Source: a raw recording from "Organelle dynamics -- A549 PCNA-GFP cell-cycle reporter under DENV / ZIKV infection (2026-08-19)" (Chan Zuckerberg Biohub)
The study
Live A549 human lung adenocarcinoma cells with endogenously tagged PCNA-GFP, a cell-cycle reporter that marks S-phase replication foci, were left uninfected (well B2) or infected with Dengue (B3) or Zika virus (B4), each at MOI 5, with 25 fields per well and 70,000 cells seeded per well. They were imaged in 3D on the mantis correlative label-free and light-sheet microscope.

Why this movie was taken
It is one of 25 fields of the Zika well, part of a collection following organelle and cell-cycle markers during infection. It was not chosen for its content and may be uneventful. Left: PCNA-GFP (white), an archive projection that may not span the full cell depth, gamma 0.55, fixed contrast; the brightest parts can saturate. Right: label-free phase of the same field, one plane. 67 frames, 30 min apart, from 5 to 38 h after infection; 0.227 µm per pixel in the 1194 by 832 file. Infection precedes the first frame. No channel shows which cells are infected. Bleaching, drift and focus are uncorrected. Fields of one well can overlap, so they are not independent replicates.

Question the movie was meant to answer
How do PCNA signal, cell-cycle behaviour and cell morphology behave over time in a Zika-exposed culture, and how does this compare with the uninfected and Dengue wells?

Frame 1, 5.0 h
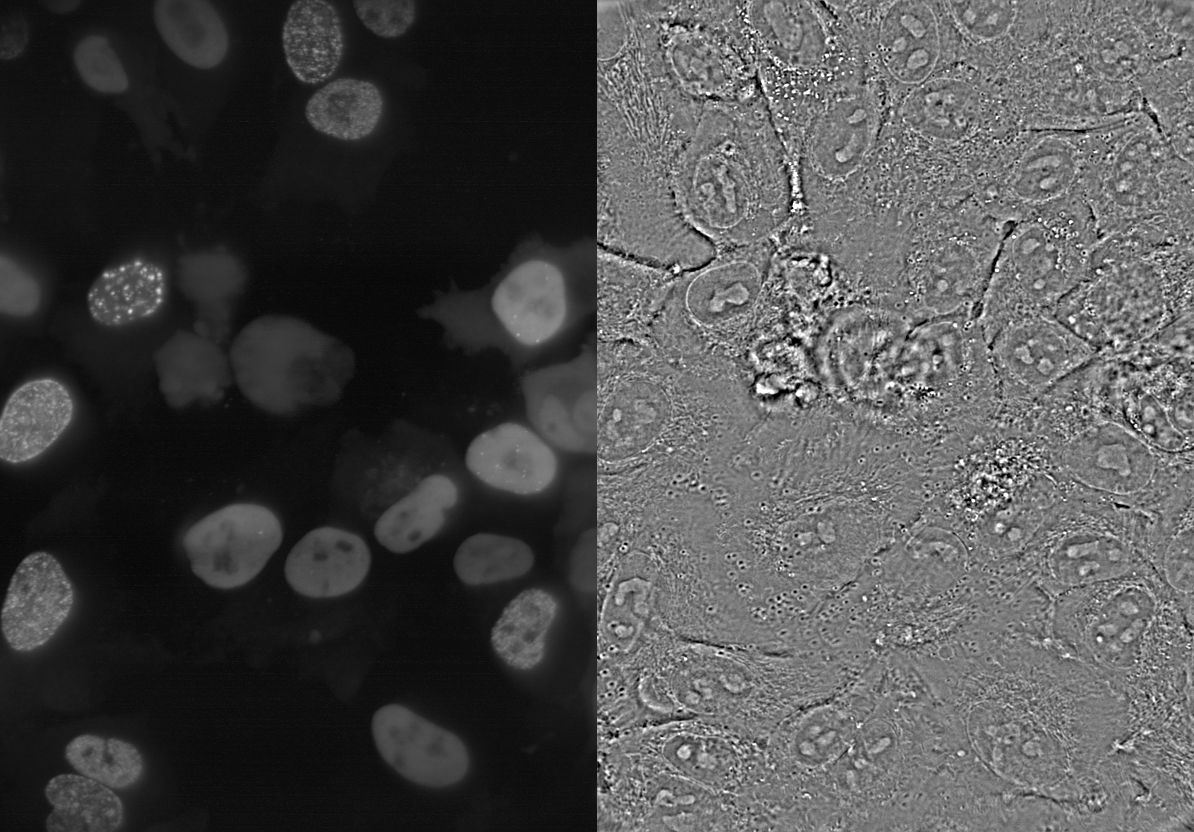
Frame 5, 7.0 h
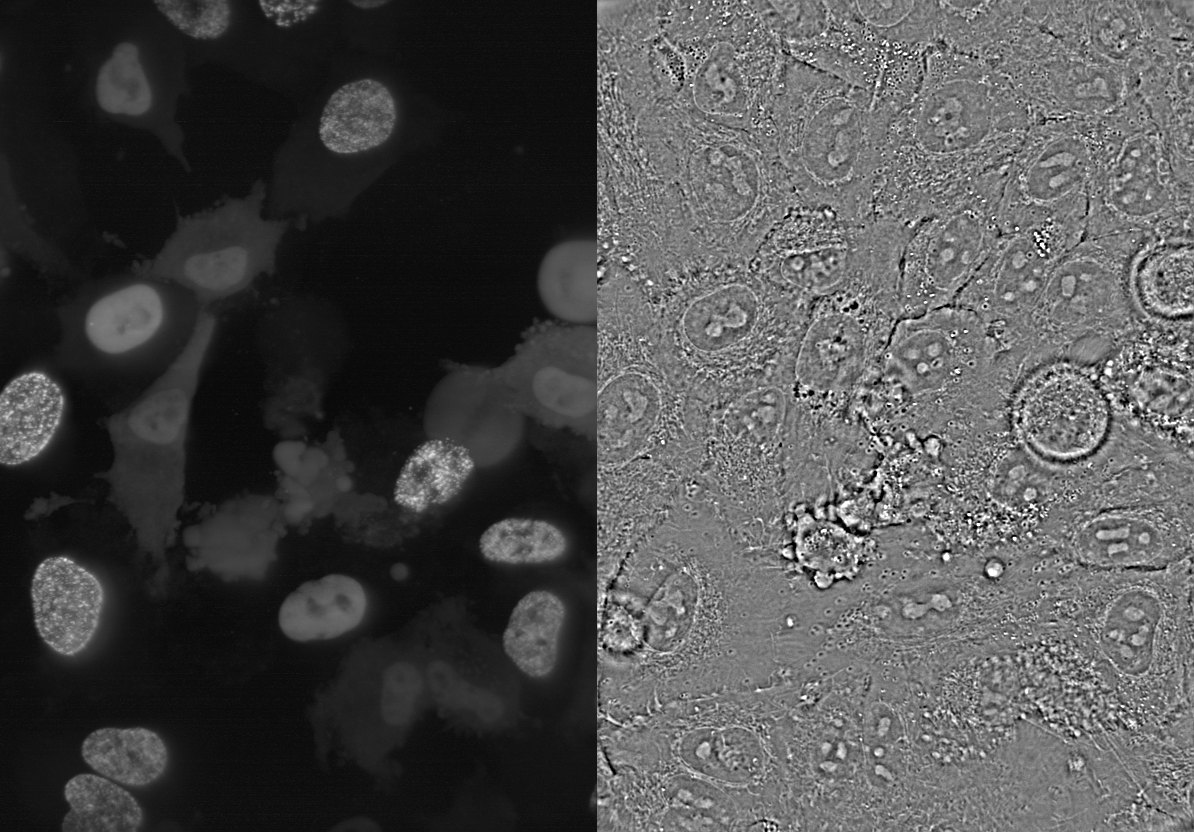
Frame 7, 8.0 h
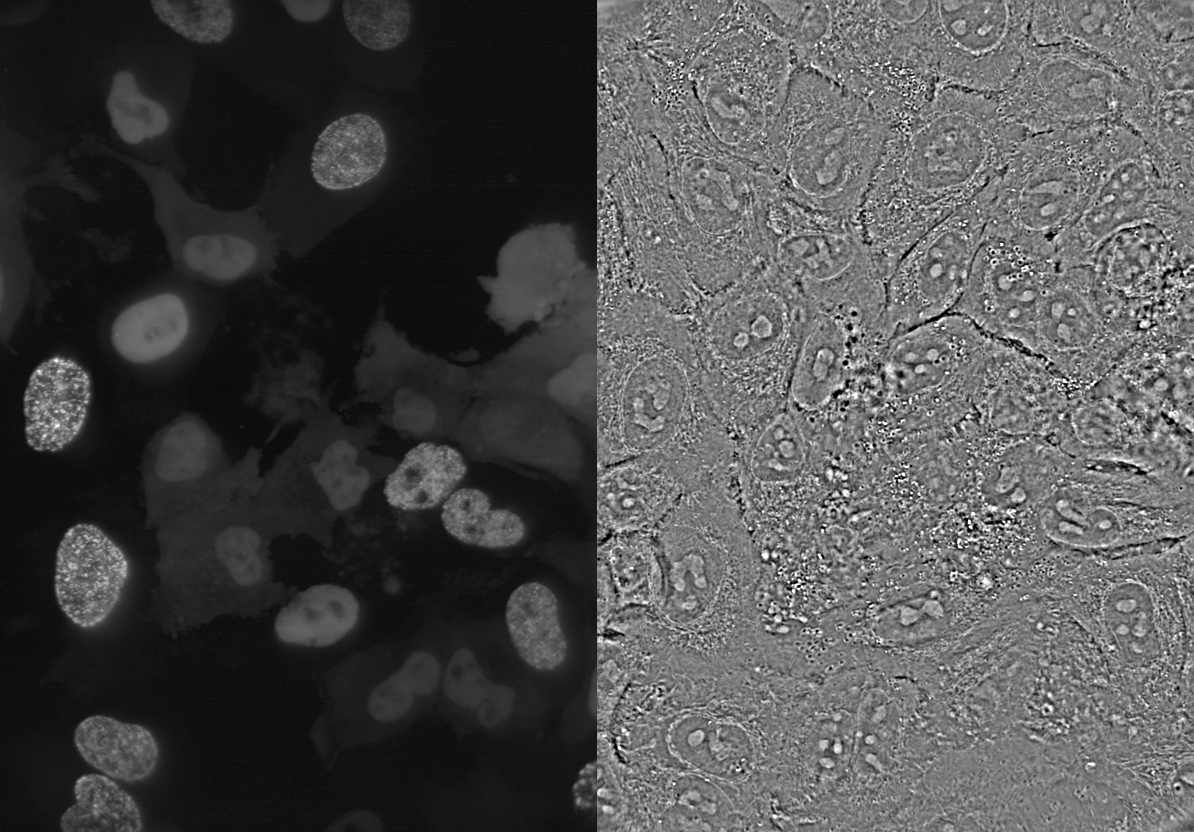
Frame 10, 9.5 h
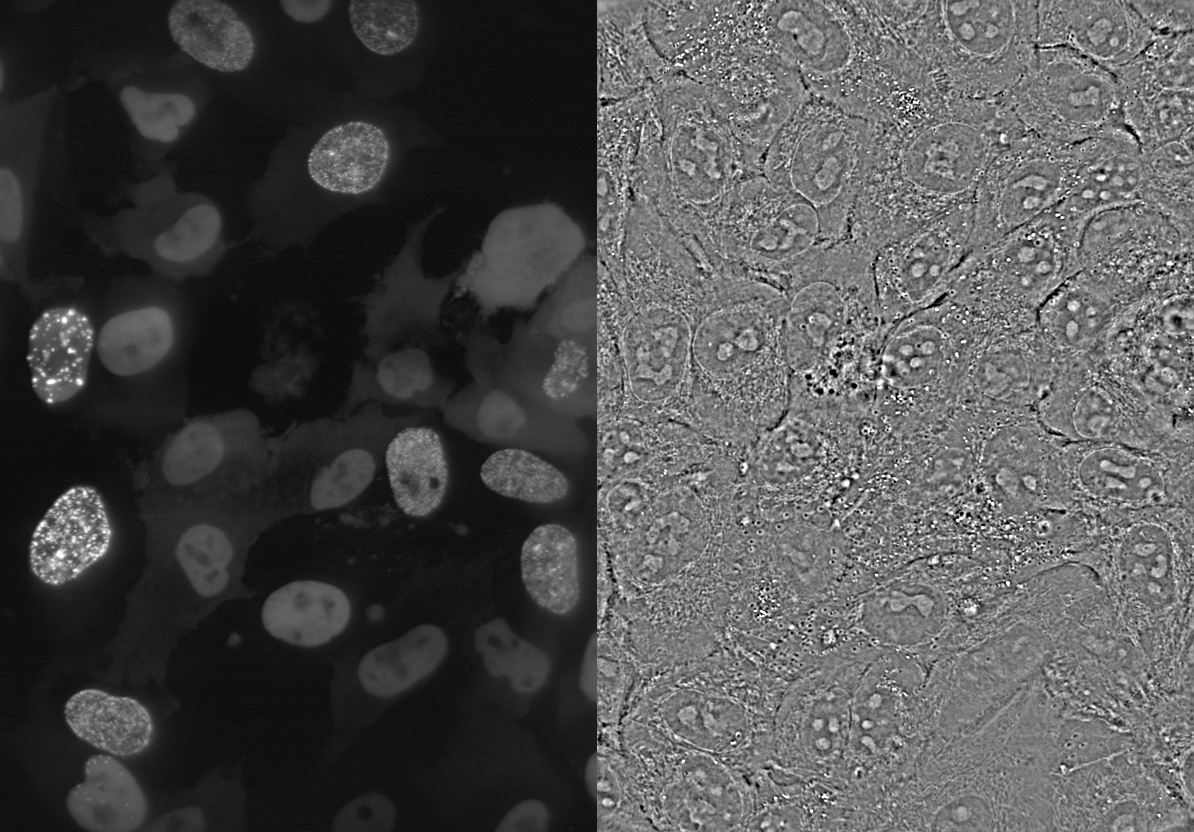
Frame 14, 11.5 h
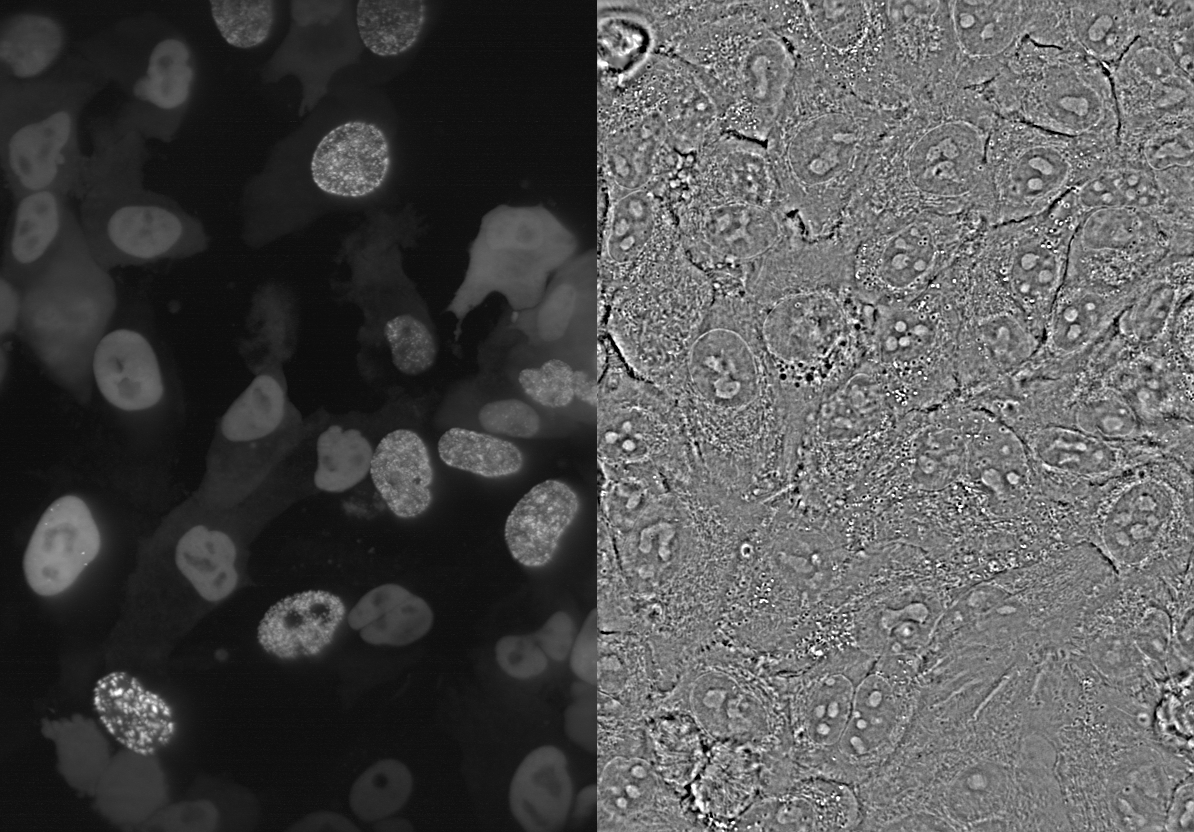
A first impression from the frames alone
Poor nuclear retention of PCNA seems to recur within one lineage, starting long before the deaths. Seen: at 5-6.5 h a right-edge cell with a bright nucleus already shows PCNA in a ragged cytoplasmic process. After mitosis at about 7-7.5 h it has no distinct PCNA nucleus until about 12-12.5 h, while other daughters of the same age regain one in about 1 h. It then replicates with visible cytoplasmic PCNA, is nearly free of foci by 23.5 h, and divides by 26.5 h. The two cells I trace from it still show whole-cell PCNA without a clear nucleus at 38 h, over 11 h later. Inference: a heritable envelope, import or expression-level trait could explain this, and it began too early to be blamed easily on late Zika damage. It weakens the summary's virus-linked reading of slow PCNA return. Tracing after 29 h is moderately certain because cells overlap.

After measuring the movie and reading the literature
Slow return of PCNA to nuclei after division
After dividing, one cell in a Zika-exposed culture took about five hours to gather the replication protein PCNA back into its nucleus, and its own daughters had still not clearly done so up to 12 hours after their division, but an unrelated cell nearby and one uninfected cell show similar delays of several hours, so a trait passed down one family is not needed to explain it.

PCNA spills into the whole cell when the nuclear envelope breaks down and must be re-imported when daughters rebuild nuclei. The first reader saw a line of cells in a Zika-exposed field where this seemed to fail repeatedly, and suggested a heritable defect.

What was not testable comes first. The original sister left the field, no channel shows infection, only a 2D projection is available, and mitoses were not exhaustively counted. Cause is therefore untested.

The central sighting is real. The right-edge cell rounds at 7.0 h. Its one visible daughter has a nuclear/cytoplasmic PCNA ratio of 0.85-0.92 between 9.5 and 11 h, although phase outlines its nucleus. The ratio passes 1 at 11.5 h and reaches 1.56 as replication foci appear at 12.5 h. A neighbour dividing at the same time reads 1.95 within about half an hour. The daughter divides at 26.0 h. Both granddaughters then read mostly 0.6-0.9; the polygonal one is 0.63 at 38 h. Two readings, 1.18 and 1.50, went the other way, and the elongated cell partly leaves the frame.

The heritable reading is weak. First, the mother does not retain PCNA poorly: her G2 ratio is 5-6, and the daughter's about 3. Second, the delay is not confined to this line. A neighbour with a clean pre-mitotic nucleus (7.9) divides at about 29 h, and a daughter stays near 1 until 34.5 h, then rises to 1.66 at 36.5 h. Third, in an uninfected field one division yields a fast sister (3.0 at 4 h) and a slow one (1.06 at 4 h, 1.79 at 7 h, 3.05 at 10 h).

The best-supported account, about 50%, is cell-to-cell variation in how fast PCNA re-concentrates after mitosis. Two simple explanations of that variation failed: the uninfected slow cell is dim, so brightness is not the rule, and it recovered hours before its foci appeared, so S-phase loading is not required.

The reader was right that the early episode is poor evidence for Zika damage. But 4 of the 5 slow cells measured are in the Zika field, and the granddaughters are slower than the uninfected case, so an additional late effect of infection or crowding is possible (about 20%); published nucleoporin loss makes it plausible. Projection may also pull ratios towards 1, especially after about 29 h when cells overlap (about 15%).

Low nuclear PCNA in early G1, rising later, is published. What may be left as new is a multi-hour lag behind a visible nucleus, with one discordant sister pair. The archive's 3D stacks and lineage graph could settle it.

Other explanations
1. Heritable import, envelope or expression trait (about 15%). For: two successive generations; unusually bright cytoplasm along the line; G2 N/C lower than the 8.9-11 of two others. Against: mother 4.9-6.3 in G2; full recovery in S phase; 1 unrelated Zika-field cell and 1 uninfected cell also slow; the uninfected sister pair is discordant. Untested: the original sister was not seen. Inherited high PCNA with excess in the cytoplasm is not excluded.

2. Late Zika action on nuclear transport or post-mitotic recovery (about 20%, mainly for cells born after 26 h). For: 3 slow cells from 2 families at 31-38 h; nucleoporin loss at 24 h and later is published (PMC7354628, opened). Against: infection of any cell unknown; the 7-12 h episode is early; 1 uninfected case; one late Zika cell recovers in about 6-7 h.

3. Projection, thickness or overlap (about 15%). A projection sums cytoplasm above and below the nucleus, which can pull N/C towards 1, especially in rounded cells just after division, and could produce part of the effect. Against for the daughter: at 10-12 h it is spread, largely free of overlap, and its phase-visible nucleus is isointense while neighbours contrast strongly. For the granddaughters, overlap remains a real uncertainty, and a ratio below 1 can come from uneven thickness.

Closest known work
- PMC5464964 (opened in passages), nearest: endogenous mRuby-PCNA reporter. Same: PCNA redistributes to the cytoplasm at envelope breakdown; nuclear PCNA stays low for the first 8-10 h after mitosis and then rises. Left as new: N/C near 1 for 4-7 h with a phase-visible nucleus, and one discordant sister pair; neither is in the passages read.
- PMC11311332 (opened in passages): PCNA-mCherry HeLa; states PCNA is scarce at the start of G1 and peaks in S. No slow-return cells in the passages read.
- PMC7354628 (opened in passages): Zika/dengue NS2B3-linked nucleoporin loss in Huh7, with Western blot changes at 24 hpi. A possible route to failed import; other cell line, no PCNA, no live division.
- PMC11429855 (not opened, abstract): RanGAP1/Nup93 degradation blocks nuclear transport at mitotic exit; engineered, no virus.
- PMC5180086 (not opened): Zika-induced mitotic abnormalities in neural progenitors; not PCNA localisation.
- PMC10359942 and PMC5364389 (not opened): mother-to-daughter p21 memory; cell-cycle fate, not PCNA localisation.

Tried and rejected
- Repeated frames: none flagged; saturation negligible.
- Gamma and black point: ratios recomputed on a linear scale with local background and ROI jitter.
- 'Bright, thick cells are slow' was my first account; dropped because the uninfected slow cell is dim.
- 'S-phase entry completes recovery' was also dropped as a general rule: it fits the traced daughter but not the uninfected slow cell, which recovered hours before its foci.
- B2_0004 as a second uninfected slow case: dropped, it recovers in about 2-2.5 h.
- First ROIs on the unrelated Zika-field daughter (f53-56) missed the phase nucleus and were replaced in a check.
- Uninfected 'no-nucleus' cells at (90,540) and (270,750) in B2_0036 and the flat cell at (170,110) in B2_0004 were not used: no nucleus resolved in phase, so they may be fragments, anucleate or out of plane.
- Lower-centre cells after f51 in main were not measured: overlap with debris.
- Unreliable ROIs, not used: other7 f46 G2 (near-zero cytoplasm, 148), other7 f58 second cell and other8 f67 (partly off nucleus), other7 d2 and d4 magnitudes (cytoplasm near background).

